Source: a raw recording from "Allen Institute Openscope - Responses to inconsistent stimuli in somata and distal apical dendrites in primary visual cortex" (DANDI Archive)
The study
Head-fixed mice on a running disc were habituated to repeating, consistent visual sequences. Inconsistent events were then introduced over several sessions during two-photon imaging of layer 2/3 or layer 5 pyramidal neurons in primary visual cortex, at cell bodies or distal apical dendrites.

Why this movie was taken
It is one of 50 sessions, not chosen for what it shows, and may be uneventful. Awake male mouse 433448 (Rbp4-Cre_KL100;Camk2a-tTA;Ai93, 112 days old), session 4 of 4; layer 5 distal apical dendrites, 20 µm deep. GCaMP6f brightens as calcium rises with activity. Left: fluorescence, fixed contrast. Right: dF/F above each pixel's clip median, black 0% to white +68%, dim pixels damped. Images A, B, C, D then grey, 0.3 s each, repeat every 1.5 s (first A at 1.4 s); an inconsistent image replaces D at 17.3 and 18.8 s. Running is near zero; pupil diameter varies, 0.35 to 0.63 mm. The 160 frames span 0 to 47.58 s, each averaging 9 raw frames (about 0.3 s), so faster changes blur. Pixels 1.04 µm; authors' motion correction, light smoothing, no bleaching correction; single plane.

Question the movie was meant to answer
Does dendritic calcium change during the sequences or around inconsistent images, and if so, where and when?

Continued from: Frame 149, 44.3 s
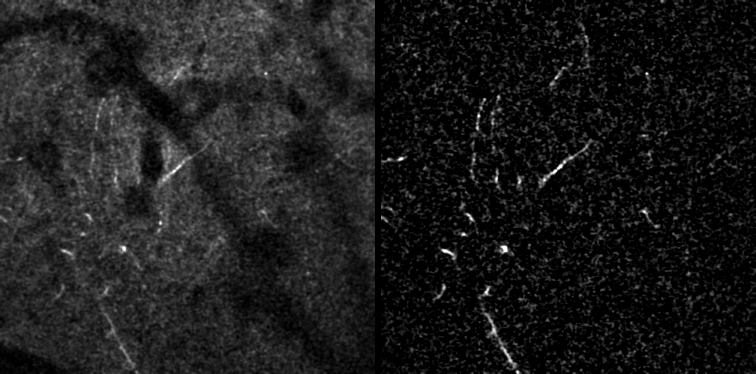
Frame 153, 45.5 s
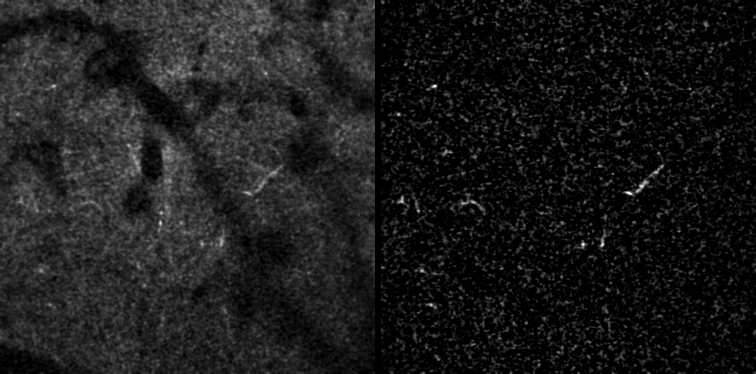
The broad tuft event ends abruptly, and after about half a second of near silence a different, smaller set of branches takes up calcium. By 44.6 s, near grey onset, the oblique branch, the long process and the parallel processes are near noise in dF/F, and the group as a whole has fallen to about a quarter of its peak. That is close to the first step of the fall after 12.0 s, so ending of the burst is enough to explain it. Only short segments at the field edge go the other way and brighten, probably another neuron, with weak traces of a few spots elsewhere. The vessels stay in place.

The tufts are silent around A and B. Now, near C onset, a kinked process across the large vessel, a curved segment on the far side of the oval vessel and a few short segments light together, suggesting a spike or burst shared by a few branches. The previous C coincided with a different group, which argues against fixed recruitment by this image, although the mean orientation of the images also changes between repeats. The beaded process below the oval vessel stays visible in raw fluorescence but dark in dF/F, so it remains near focus without a clear calcium rise.

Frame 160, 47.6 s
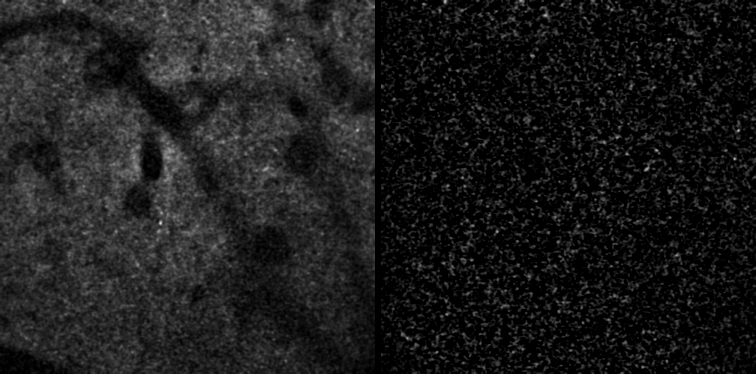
The last group of branches broadens into one brief burst, then individual branches end the clip almost silent. By 45.8 s, near D onset, the kinked process is still lit and is joined by a process beside the smaller vessel and scattered segments on both sides of the large vessel, while the curved segment beyond the oval vessel has gone dark. This suggests a spike shared across one tuft or several neurons, with separate branches dropping out. By 46.1 s under a third of the calcium rise remains, an ordinary decay, with the vessels unchanged.

In B, at 46.7 s, a faint oblique segment lights just below the beaded process, and a compact spot is raised at 47.0 and 47.3 s, probably a small branch or one crossing the plane. This C and D recruit no broad group, unlike the previous two.

Across the clip, resolved branches fire in sparse, changing bouts, with no clear, lasting change around the inconsistent images. The unresolved mesh does follow the sequence: it is dimmer around A and B and brighter in C, D and grey in 28 of 31 cycles, by about 2% on average, most simply explained by weak calcium spread over many dendrites.

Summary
Layer 5 pyramidal neurons end their apical tufts here, around dark vessels. In other work, single V1 layer 5 neurons show calcium transients shared across most tuft branches, coupled to somatic bursts or strong tuft depolarization (PMC6974354). In this movie, calcium rose in sparse sets of branches, usually for under a second, and the active set kept changing. The broadest events came at 0.3–1.2, 11.7–12.0, 12.9–13.5, 44.0–44.3 and 45.8 s, with smaller strong ones at 26.9, 37.4 and 41.0 s. Many separate branches lit together, suggesting somatic bursts or tuft-wide dendritic spikes, although shared parentage was not visible. Most groups lost about a quarter to three quarters of their signal in 0.3 s and were near noise within 0.6–0.9 s, as expected for GCaMP6f after spiking stops. The vessels kept their outlines through these changes, so no depth shift is needed to explain them. From 30.8 to 35.3 s almost no branch was bright. Beneath the bouts, the unresolved mesh rose and fell with the 1.5 s sequence, and it was brightest during the first 6 s, when the pupil was widest.

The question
Dendritic calcium does change during the sequences, at two scales. The mesh as a whole is dimmer around A and B and brighter through C, D and grey in 28 of 31 cycles, by about 2% on average. It changes in every quarter of the field and more where the tissue is brighter, so summed calcium in many dendrites is likelier than added screen light. Two of three other image-sequence recordings show a 1.5 s rhythm, with different timing, and neither flowing-squares recording does. Resolved branches are not reliably locked to one image, though changing mean orientation between repeats could hide tuning. After the first inconsistent image, small groups beyond the large vessel flashed at 17.7 and 18.0 s, smaller than the consistent-sequence event at 13.2 s. After the second, no branch lit through the next A. The mesh rise in both cycles was within the usual range. Thus no clear surprise signal appears, but two events, 0.3 s averaging and one shallow plane cannot exclude a weak one.

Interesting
1. Some branches fire as recurring groups. A far-corner set beyond the smaller vessel fired around B and C at 9.3–9.6, 13.8–14.1 and 41.0–41.3 s. A long beaded process lit at 1.2, 2.4, 3.6, 8.1, 11.1, 14.7 and 17.1 s, mostly between C and grey, but not clearly afterwards. Each may be a tuned neuron driven only by some orientations. Confidence in the recurrence is high, in the tuning low. Test: sort responses by mean orientation over the whole session and trace branches in volumetric stacks.

2. Mesh brightness and pupil size move together: over 2 s averages the correlation is 0.82, falling after about 6 s and partly recovering near 44–47 s. This argues against bleaching alone and fits arousal, but both signals drift slowly and one clip cannot separate them. Test: repeat over the whole session, then silence neuromodulatory or feedback axons.

3. A beaded process below the oval vessel keeps a bright spot in raw fluorescence from 0.0 to 47.6 s with little dF/F change, even when a neighbouring branch a few micrometres away fired at 12.0 s. It could have high expression, raised resting calcium, or be unhealthy. Confidence in its persistence is high, in the cause low. Test: co-express a calcium-insensitive red marker and measure lifetime with a suitable calcium sensor.

